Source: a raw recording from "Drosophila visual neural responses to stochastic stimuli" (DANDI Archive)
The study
The authors manipulate ion channel expression in single cell types of the fly motion-detection circuit and ask how the timing of excitatory and inhibitory inputs relates to the speed tuning of motion detection. T4 cells (light edges) receive excitation from Mi1 and Tm3 and inhibition from Mi4 and CT1.

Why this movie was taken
It is one of many recordings collected to measure visual responses of individual cell types in control and manipulated flies. Here, in a living female Drosophila with RNAi against the calcium channel cacophony in Mi1, Tm3 neurons in the optic lobe express GCaMP6f (brighter when calcium rises). Two-photon imaging, 930 nm; one greyscale fluorescence panel. The clip is an arbitrary excerpt (raw frames 2897-3676 of 11577), four raw frames averaged per movie frame, about 0.31 s apart, 0 to 59.69 s at the stated 13 Hz (the series header says 3 Hz, taken to be an error). Averaging hides faster changes. Visual stimuli were used in the session, but what was shown when is not stored; horizontal stripes or uniform flicker are probably stray stimulus light. Frames appear already motion-corrected (black margins and jumps possible); light smoothing, fixed contrast, no bleaching correction. Scale not recorded; orientation may be rotated or mirrored.

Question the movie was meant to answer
Does Tm3 calcium fluorescence change over this minute in a fly with cacophony knocked down in Mi1, and if so where and when?

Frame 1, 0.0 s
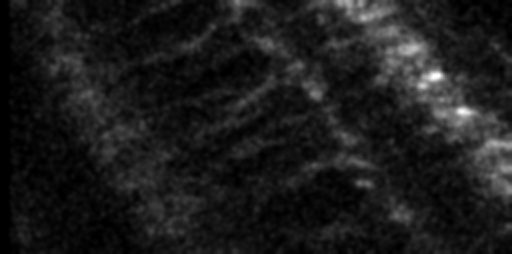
Tm3 neurons are columnar cells that carry brightening signals through the medulla. From other work, they are a main target of the lamina cell L1, and their calcium rises when light comes on. That sign inversion is spread over several synapses, using both glutamate-gated chloride channels and GABA receptors (PMC6845231). Tm3 axons carry the machinery to release acetylcholine (PMC5413067), and they contact T4 dendrites in medulla layer M10, alongside Mi1 (PMC5435463). Tm3 also sends an axon on to the lobula. Cacophony is the fly's main presynaptic calcium channel, so its knockdown probably alters Mi1's calcium entry and output. Tm3 itself is not targeted, so the recording asks whether its activity persists beside altered Mi1 cells, or changes through shared circuitry.

The Tm3 population here forms layered arbors joined by thin, roughly parallel neurites, the repeating columns of the neuropil. One outer band of arbors is brightest, an intermediate row of swellings is weaker, and the band at the opposite side is diffuse and faint. Three layers fit the M1, M5 and M9/10 sites where Tm3 calcium has been recorded before, but which is M10 cannot be settled from this view. Within the brightest band, a few compact spots, probably varicosities, outshine their neighbours. They could hold more calcium, more indicator or more membrane in focus, so this frame sets a baseline and does not yet show a response.

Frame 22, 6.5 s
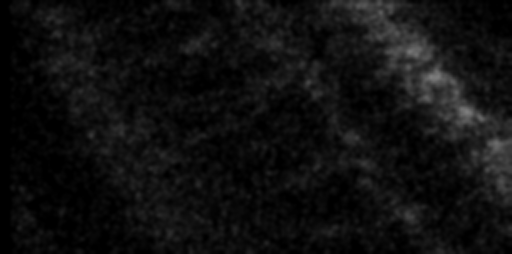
The Tm3 population brightens for about half a second and then loses calcium together, probably because its excitatory drive stops. All three layers gain until about 0.6 s. Between 0.9 and 1.2 s the arbors of the brightest band, the intermediate swellings, the neurites and the diffuse opposite band all fall in one step, by roughly 15 to 30%. They then stay low with only small fluctuations until 6.2 s. The neurites look as if they vanish, but they remain faintly in the same places.

The compact varicosities behave differently. They stay strong on the dimmer background, at regular intervals along the band, probably one cluster per column. They may hold steady calcium or more indicator. At 6.5 s every compartment, varicosities included, drops by a further 30% or so. Because the layers lie far apart and fall by the same fraction, a loss of calcium explains this better than one structure leaving focus, although movement can still change varicosity outlines. With no stimulus timing, the falls cannot be tied to a light change, nor to the Mi1 knockdown.

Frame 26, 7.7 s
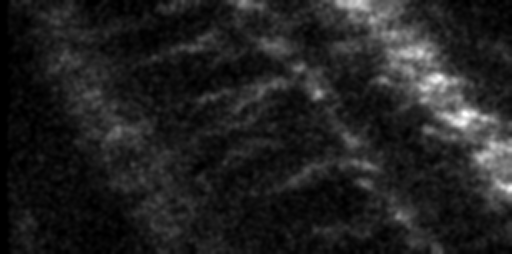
The Tm3 population takes on calcium in two steps, probably because its excitatory drive returns. Between 6.5 and 6.8 s every layer gains: the neurites by about three quarters, the intermediate swellings by nearly two thirds, the diffuse opposite band by nearly half and the arbors of the brightest band by about a quarter. The neurites return in nearly their earlier places. The level then holds until 7.4 s.

Between 7.4 and 7.7 s the second step is larger and more even: arbors, varicosities, swellings, neurites and opposite band all rise by roughly 45 to 70%. Connected compartments rising together across many columns is what shared depolarisation should give, with calcium entering through Tm3's own voltage-gated channels, which the Mi1 knockdown does not target. Defocus should affect thin neurites much more than a broad diffuse layer, yet both rise. New spots along the band show that some movement contributes. No stimulus can be assigned.

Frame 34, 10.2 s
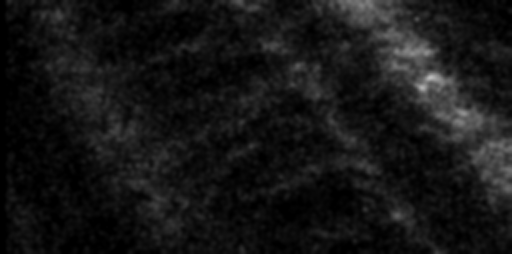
The Tm3 population stays raised in calcium for about two seconds, with one brief dip, and then drops sharply. The dip comes at 8.3 s, when the arbors of the brightest band lose about a quarter of their signal, while the neurites stay crisp. A sideways shift of the tissue accompanies it, so its cause is uncertain. By 8.6 s all layers are high again and remain so until 9.8 s. The varicosities blur into one broad band at 8.9 s and sharpen by 9.5 s, so their outlines depend partly on movement while the overall level does not.

Between 9.8 and 10.2 s every layer dims together, by about a quarter to a third, and the varicosities lose more. The neurites and swellings keep the layout they had while bright, so the tissue is probably near the same depth, and GCaMP6f can fall this fast. Tm3's drive therefore probably weakened briefly across columns. A ring-like varicosity at 10.2 s shows that some local movement or uneven calcium remains.

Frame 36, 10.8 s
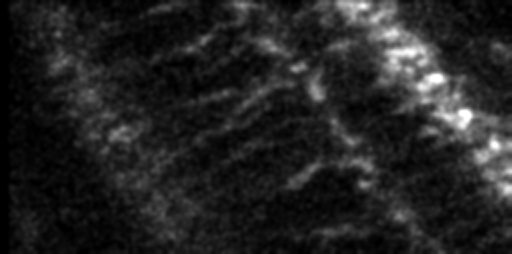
The Tm3 population regains calcium within about 0.6 s, so the fall at 10.2 s was a brief dip inside a longer active spell. The return starts by 10.5 s, when every layer has already gained 10 to 25%, and is complete by 10.8 s. Over both steps the arbors of the brightest band, the intermediate swellings, the neurites and the diffuse opposite band rise by similar factors, about 1.6 to 1.9, and the varicosities double. A shared depolarisation should lift connected compartments like this, and GCaMP6f can brighten this fast.

The neurites and swellings are unusually crisp at 10.8 s, and a ring-like varicosity becomes a compact spot, so a steadier or better placed plane adds to the view. Yet sharper focus alone should do little for the diffuse opposite band, which gains about 60%. Without stimulus timing the rise cannot be tied to a light change, nor to the Mi1 knockdown.

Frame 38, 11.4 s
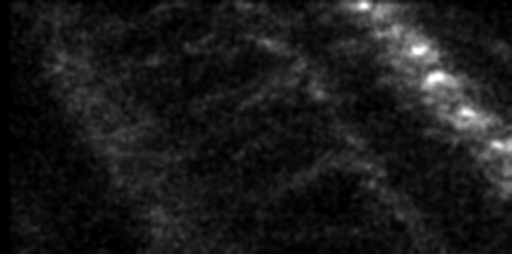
The Tm3 population is losing calcium together, probably as its drive falls, while its varicosities resist the change. From 10.8 to 11.4 s the arbors of the brightest band, the intermediate swellings, the neurites and the diffuse opposite band each fall by about a quarter to two fifths. The varicosities lose only about a tenth, so they stand out as a regular row, probably one bright site per column. The same separation followed the shared drop at 1.2 s.

The varicosities also change form: one becomes an arc and the next a small cap above a ring-like outline, while compact spots sharpen in the columns on either side. This suggests a small change of depth on top of the calcium fall. The ring may be terminal branches surrounding a column's core, though that is a guess. The compact sites might also hold more indicator, or keep their calcium longer than the fine arbors. No stimulus or Mi1 effect can be assigned.

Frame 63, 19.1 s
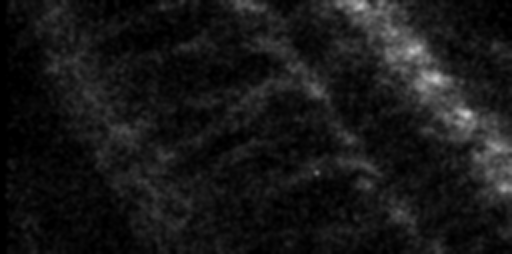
The Tm3 population spends about five seconds at low calcium and then becomes active again, so its activity is starting to look rhythmic. By 12.3 s all layers are low: arbors, intermediate swellings, neurites and the diffuse opposite band have each lost a further fifth or so since 11.4 s, while the varicosities stay compact and strong. After a short trough at 16.3 s, every layer rises together: by 16.9 s arbors, swellings and neurites have about doubled and the opposite band has gained about 60%. The raised level holds, with brief dips around 17.5 s, and is falling back at 19.1 s.

Shared falls near 1.2 and 11.4 s, and shared rises near 6.8 and 16.6 s, lie about ten seconds apart. This suggests drive that is switched on and off, probably by the visual stimulus, though its timing is not stored. The varicosities do not follow: they weaken at the trough and stay modest while the arbors brighten, so the band looks broad. They may sit at a slightly different depth, or be less responsive. No Mi1 effect is shown.

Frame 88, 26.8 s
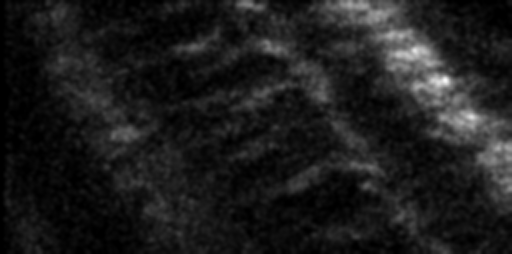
The Tm3 population completes another active spell, goes quiet for about four seconds and becomes active again. Arbors, swellings, neurites and the diffuse opposite band peak together at 20.6 s. By 22.2 s all have lost about 35 to 45%, and they stay low until 25.5 s. At 25.8 s every layer rises by 35 to 60%, and by 26.8 s neurites sharpen across several columns and the arbors fill in between the varicosities. The spacing repeats the roughly ten-second rhythm, and Tm3 cells in control flies from the same study show one too, so an alternating visual stimulus probably imposes it.

The varicosities again go their own way. They condense to about one bright spot per column by 21.5 s, stay strong through the quiet spell and merge into a patchy band by 26.8 s. Slight movement between spells could select them, or their calcium could follow the drive less closely. Either way, the neurites' fading is not simple loss of focus, because the broad opposite band fades with them. No Mi1 effect can be assigned.

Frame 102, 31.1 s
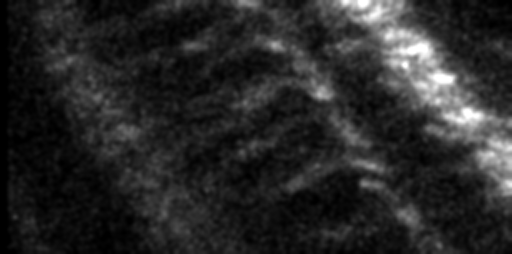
The Tm3 population is in an active spell in which calcium rises and falls quickly and in step across layers. All layers peak at 27.4 s, drop by 27.7 s, climb to a second peak at 28.9 s and drop again at 29.5 s. They are back by 29.8 s, only one frame later. At the 29.5 s low the neurites still show, faintly, the layout they have while bright, so the tissue has probably not moved far, and calcium clearing after brief losses of drive is the simpler explanation. Varying light during the stimulus could produce this.

By 31.1 s the population reaches its strongest level yet. The arbors between the varicosities gain about half over 30.5 s, and the swellings, neurites and opposite band gain about a quarter. Tm3 cells therefore probably depolarise across several columns, with calcium entering most where the fine arbors are. Neurites look softer than at 28.9 s, so a small depth shift may favour this band. Neither a specific stimulus nor an Mi1 effect can be assigned.

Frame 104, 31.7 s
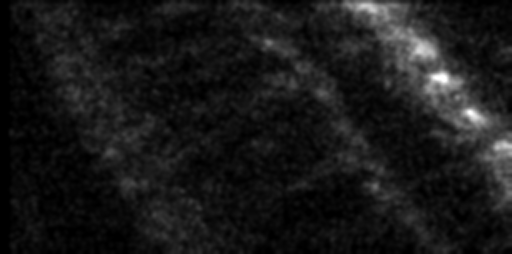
The Tm3 population loses calcium in every layer within about 0.6 s, probably because the drive behind this active spell ends. From 31.1 to 31.7 s the arbors of the brightest band, the intermediate swellings and the neurites fall by nearly half, and the diffuse opposite band by a third. Such even losses in layers that lie far apart fit falling calcium, which GCaMP6f can follow at this speed. The drop comes ten seconds after the last sustained one, near 21.5 s, and so extends the rhythm.

The varicosities lose only about a quarter. At 31.4 s they become more compact while the arbors around them already dim, and at 31.7 s two persist at almost the same column positions as a neighbour softens into a patch. They may be less responsive or hold more indicator. The neurite layout at 31.7 s is closer to that of earlier quiet spells than of active ones, so a slight shift of the tissue probably goes with the change. No Mi1 effect can be assigned.

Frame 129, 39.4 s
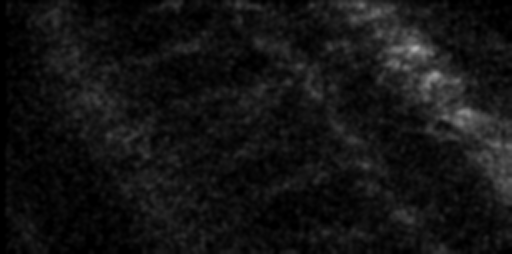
The Tm3 population stays low in calcium for over four seconds and then switches on abruptly, before sagging again. From 31.7 to 35.7 s the arbors, swellings and opposite band are weak, while the varicosities are compact, sharpest near 32.9 s. At 36.0 s all layers reach a trough. By 36.3 s, one frame later, the arbors of the brightest band nearly double, the opposite band doubles, the swellings more than double and the neurites almost triple. Neurites are crisp across many columns, so a favourable plane probably adds to the rise. The onset comes about ten seconds after that at 25.8 s, as expected if recurring stimulation drives Tm3.

The activity is not held. Every layer declines over the next three seconds to about half its 36.3 s level at 39.4 s, and the varicosities become weak, patchy arcs. From other work, Tm3's calcium response to a sustained light step is transient (PMC6845231), so fading drive or adaptation is plausible. Some shift in depth may add to it. No Mi1 effect can be assigned.

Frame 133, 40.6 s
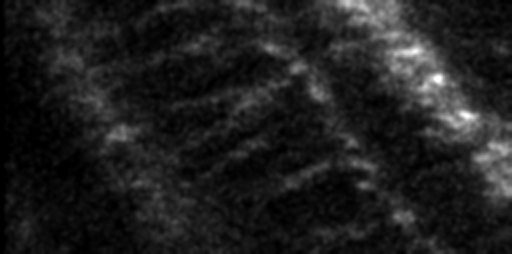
The Tm3 population regains calcium in every layer within about 0.3 s, so the low at 39.4 s was a sag within an active spell and not its end. Between 39.4 and 39.7 s the arbors, swellings and varicosities of the brightest side gain about 55 to 60%, and the neurites and diffuse opposite band about a third. The gain in the broad opposite band is hard to get from sharper focus alone, so shared depolarisation of Tm3 cells is the likelier main cause. Neurites return as crisp processes and weak arcs become compact varicosities, so a better placed plane probably contributes.

From 40.0 to 40.6 s the level creeps up by about a tenth in arbors, varicosities, swellings and opposite band, while neurites hold steady. One site in the opposite band stands out at 40.6 s. It may be one column's compartment admitting calcium, or a process crossing the plane. No specific stimulus or Mi1 effect can be assigned.

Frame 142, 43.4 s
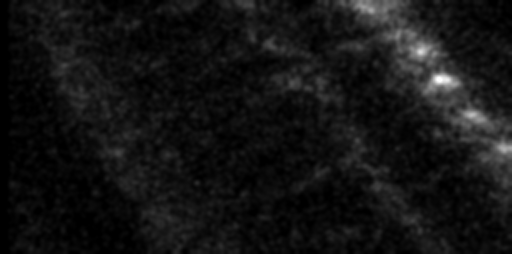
The Tm3 population ends its active spell and falls to low calcium, after a last rise confined mostly to the brightest band. Between 40.6 and 41.2 s the varicosities gain nearly a third and the arbors around them slightly, while neurites and the opposite band stay level. This may be local calcium entry in the terminals, or a plane that favours them. The single bright site in the opposite band has faded.

From 41.2 to 41.8 s every layer loses about 30 to 40%, including the diffuse opposite band, and the level keeps falling to 43.4 s. Falling drive with calcium being cleared explains this shared loss best. It comes ten seconds after the fall at 31.7 s, so the alternation of active and quiet spells continues. At 43.1 s the varicosities are compact and bright again and some neurites show, yet arbors, swellings and opposite band stay low, as in earlier quiet spells. Streaked varicosities at 41.8 s point to some movement as well. No Mi1 effect can be assigned.

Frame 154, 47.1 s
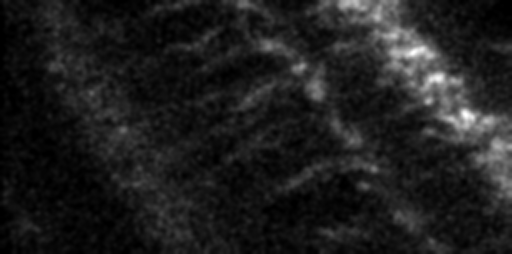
The Tm3 population leaves a quiet spell and takes on calcium together between 45.8 and 47.1 s. From 44 to 45.8 s the varicosities are compact, while the arbors around them, the swellings and the opposite band stay low, with only small fluctuations. By 46.5 s the main varicosities and a small side spot match their layout at 44.6 s, suggesting a similar depth, but the arbors between them are about 60% brighter, and the neurites and intermediate swellings nearly 40%. Shared depolarisation of Tm3 cells explains that better than refocusing alone.

After a slight dip at 46.8 s the rise completes. By 47.1 s arbors, swellings and neurites are nearly twice their 45.8 s level, and the diffuse opposite band is up by half. The onset comes about ten seconds after that at 36.3 s, so the same recurring drive, probably visual, is likely. Varicosity peaks soften into branched arbors while neurites sharpen, so the depth has probably shifted slightly too. No Mi1 effect can be assigned.

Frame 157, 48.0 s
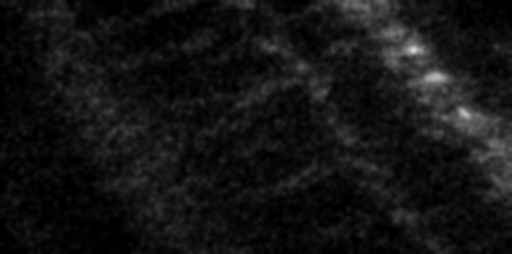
The Tm3 population briefly gives back much of the calcium gained by 47.1 s, probably because its drive dips within the active spell. At 47.4 s the branched arbors of the brightest band condense into compact varicosities, one per column, while several neurites stay crisp. Overall levels hardly change, so this step is mostly a small shift of the tissue or a local change.

The decline then spreads through every layer. By 48.0 s arbors, swellings, varicosities, neurites and the diffuse opposite band have each fallen by about 30 to 45%. The neurites that remain keep the layout of the active spells, not that of the quiet ones, which argues against a large change of depth. GCaMP6f can follow such a fall, so weakening excitatory drive to Tm3, with calcium being cleared, is the simpler explanation. It resembles the dips at 10.2 and 29.5 s, which also came early or midway in active spells. The varicosities shrink to a spot, a cap and a streak, so slight movement is mixed in. No Mi1 effect can be assigned.

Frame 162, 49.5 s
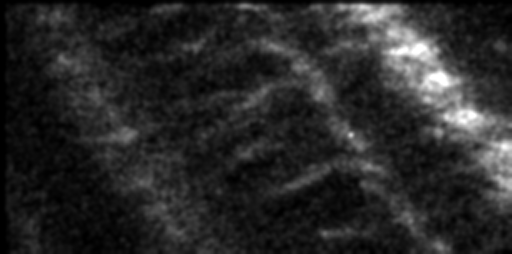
The Tm3 population recovers its calcium in two surges, so the fall at 48.0 s was only a dip within the active spell. The arbors are weakest at 48.0 s and rise from 48.3 s. By 48.9 s arbors and swellings are up by about 70 to 80%, neurites by half and the diffuse opposite band by 40%, mostly gained by 48.6 s, before the neurites turn crisp. The level sags slightly at 49.2 s.

Between 49.2 and 49.5 s all layers surge, by about 45 to 70%. The varicosity clusters keep nearly the same positions and broad outlines, while the arbors between them brighten strongly. The swellings, neurites and opposite band rise too, and the tissue between layers stays dark, arguing against stray light. Shared depolarisation of Tm3 cells, with calcium entering through their own channels, fits this well. Neurites also sharpen and one opposite-band site appears, so a favourable plane still contributes. No stimulus or Mi1 effect can be assigned.

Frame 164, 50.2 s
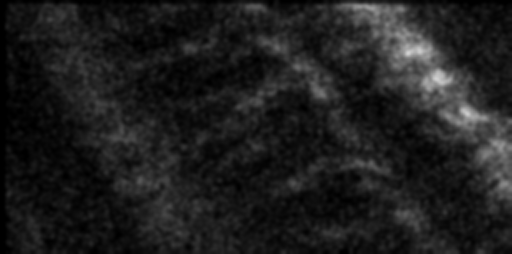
The Tm3 population loses most of the gain seen at 49.5 s within about 0.6 s, probably as calcium clears after a brief surge of drive. At 49.8 s all layers are lower, by about a fifth to a third, with the neurites falling most and the varicosities hardly at all. Two varicosities stay strong as compact spots, and one intermediate swelling stands out. The bright site in the opposite band has faded.

By 50.2 s the arbors, swellings and varicosities lose another fifth to a third, at nearly the same column spacing, and one varicosity becomes a streak beside a faint loop. The opposite band and neurites hold level in this second step, so it is not a clean, shared loss of drive, and a small shift of the tissue may be part of it. Even so, every layer is still above its level in the preceding quiet spell, so the population probably remains active. No specific stimulus or Mi1 effect can be assigned.

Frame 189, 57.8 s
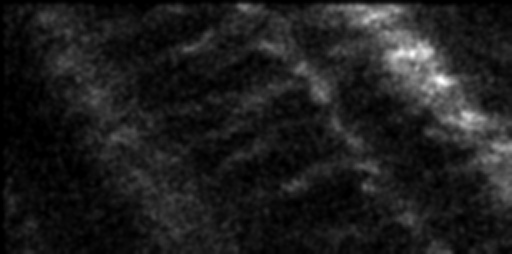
The Tm3 population finishes one active spell, is quiet for about four seconds and becomes active again. At 51.1 to 51.4 s varicosities, arbors, neurites, swellings and the opposite band are all strong. By 52.6 s the arbors, swellings and neurites have lost about 40 to 45% and the opposite band a third, ten seconds after the fall at 41.8 s. They stay low to 55.4 s while the varicosities remain compact. This repeats the earlier quiet spells, with low calcium in most of the cell and persistent compact sites.

At 56.6 s the neurites closely repeat their layout at 51.4 s, suggesting a similar plane, yet arbors, swellings, neurites and opposite band are all about a third to almost a half weaker. Low Tm3 drive explains that better than focus. From 56.9 s every layer rises, to a high level at 57.5 s that is mostly kept at 57.8 s: arbors are then up by 60% and the opposite band by half. This onset is again about ten seconds after the last, as recurring visual drive would produce. No Mi1 effect can be assigned.

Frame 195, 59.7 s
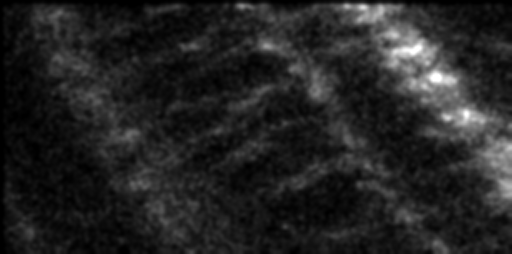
The Tm3 population dips briefly in calcium and then reaches one of its highest levels of the minute. From 57.8 to 58.5 s all layers fall together, by about 15 to 20%, while two varicosities stay compact at 58.2 s. By 58.8 s the band and intermediate swellings brighten although their outlines stay blurred, which sharper focus cannot easily explain and calcium entry across columns can. At 59.1 s arbors, swellings, neurites and the opposite band are all 40 to 70% above 58.5 s. Neurites turn crisp across many columns, so a still, favourable plane adds to the view. Most of the gain is kept at 59.7 s, so Tm3 calcium probably remains raised.

Over this minute the Tm3 population alternates between active and quiet spells of about five seconds each. Arbors, swellings, neurites and opposite band are about 40 to 50% brighter in active spells, and the compact varicosities are unchanged on average. Recurring visual stimulation is the likely cause, with movement on top, but its timing is not stored. One fly cannot show what the Mi1 knockdown changes.

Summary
Tm3 neurons carry brightening signals through the medulla in repeating columns. In other work their calcium rises when light comes on, through several synapses downstream of L1 (PMC6845231), and they contact T4 beside Mi1 (PMC5435463). Here GCaMP6f reveals Tm3 arbors in layers joined by thin neurites, with roughly one varicosity cluster per column in the brightest band.

The population alternates between active and quiet spells of about five seconds each, a ten-second cycle. Active spells begin near 6.8, 16.6, 25.8, 36.3, 46.5 and 56.9 s, and end near 1.2, 11.4, 21.5, 31.7, 41.8 and 52 s. Arbors, swellings, neurites and the opposite band all take part, while the compact varicosities stay strong throughout. Within active spells brief shared dips (10.2, 29.5, 48.0 s) and surges (31.1, 49.5, 59.1 s) are added. Movement reshapes varicosities and changes sharpness, but does not explain the cycle well. Quiet levels fall by less than a tenth over the minute, so there is no obvious run-down.

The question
Yes. Tm3 fluorescence changes over this minute, in all layers and about every five seconds. Between active and quiet spells it differs by about 40 to 50% in the arbors of the brightest band, the intermediate swellings, the neurites and the diffuse opposite band, while varicosity peaks hardly differ. Most of this is probably calcium: distant layers change together and by similar fractions, the averaged quiet view shows the same neurites in nearly the same places, and the dark tissue between gains far too little for stray light. Two control flies of the study show a ten-second alternation as well, so recurring visual stimulation probably drives it. Stimulus timing is not stored, so which light change acts, and whether Tm3 signals its onset, remain unknown. A slight layout change accompanies the cycle, so some linked movement cannot be excluded. Tm3 activity clearly persists despite the Mi1 knockdown, but other knockdown flies of the study vary widely, from weak to very large changes, so no effect of the knockdown can be claimed.

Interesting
1. The compact varicosities do not follow the cycle that the arbors around them show. They may hold high resting calcium or much indicator, or come into view through a small shift of depth in quiet spells. Confidence is low. Volumetric imaging with a calcium-insensitive red protein in Tm3 would separate these.

2. Brief dips and surges are about twice as large in active spells as in quiet ones, in every layer together, and the control flies show the same contrast. Tm3 may be following rapid light fluctuations in the stimulus; stimulus-evoked movement is the alternative. Confidence is moderate. Repeating one recorded flicker sequence would show whether the dips recur at the same moments, and darkness should abolish them.

3. Single sites in the opposite band stand out briefly (40.6, 49.5 s) while their neighbours stay faint. One column's compartment may admit calcium locally, or a process may cross the plane. Confidence is low. Fast volumetric imaging with local light stimuli would show whether the sites recur and follow one column's input.

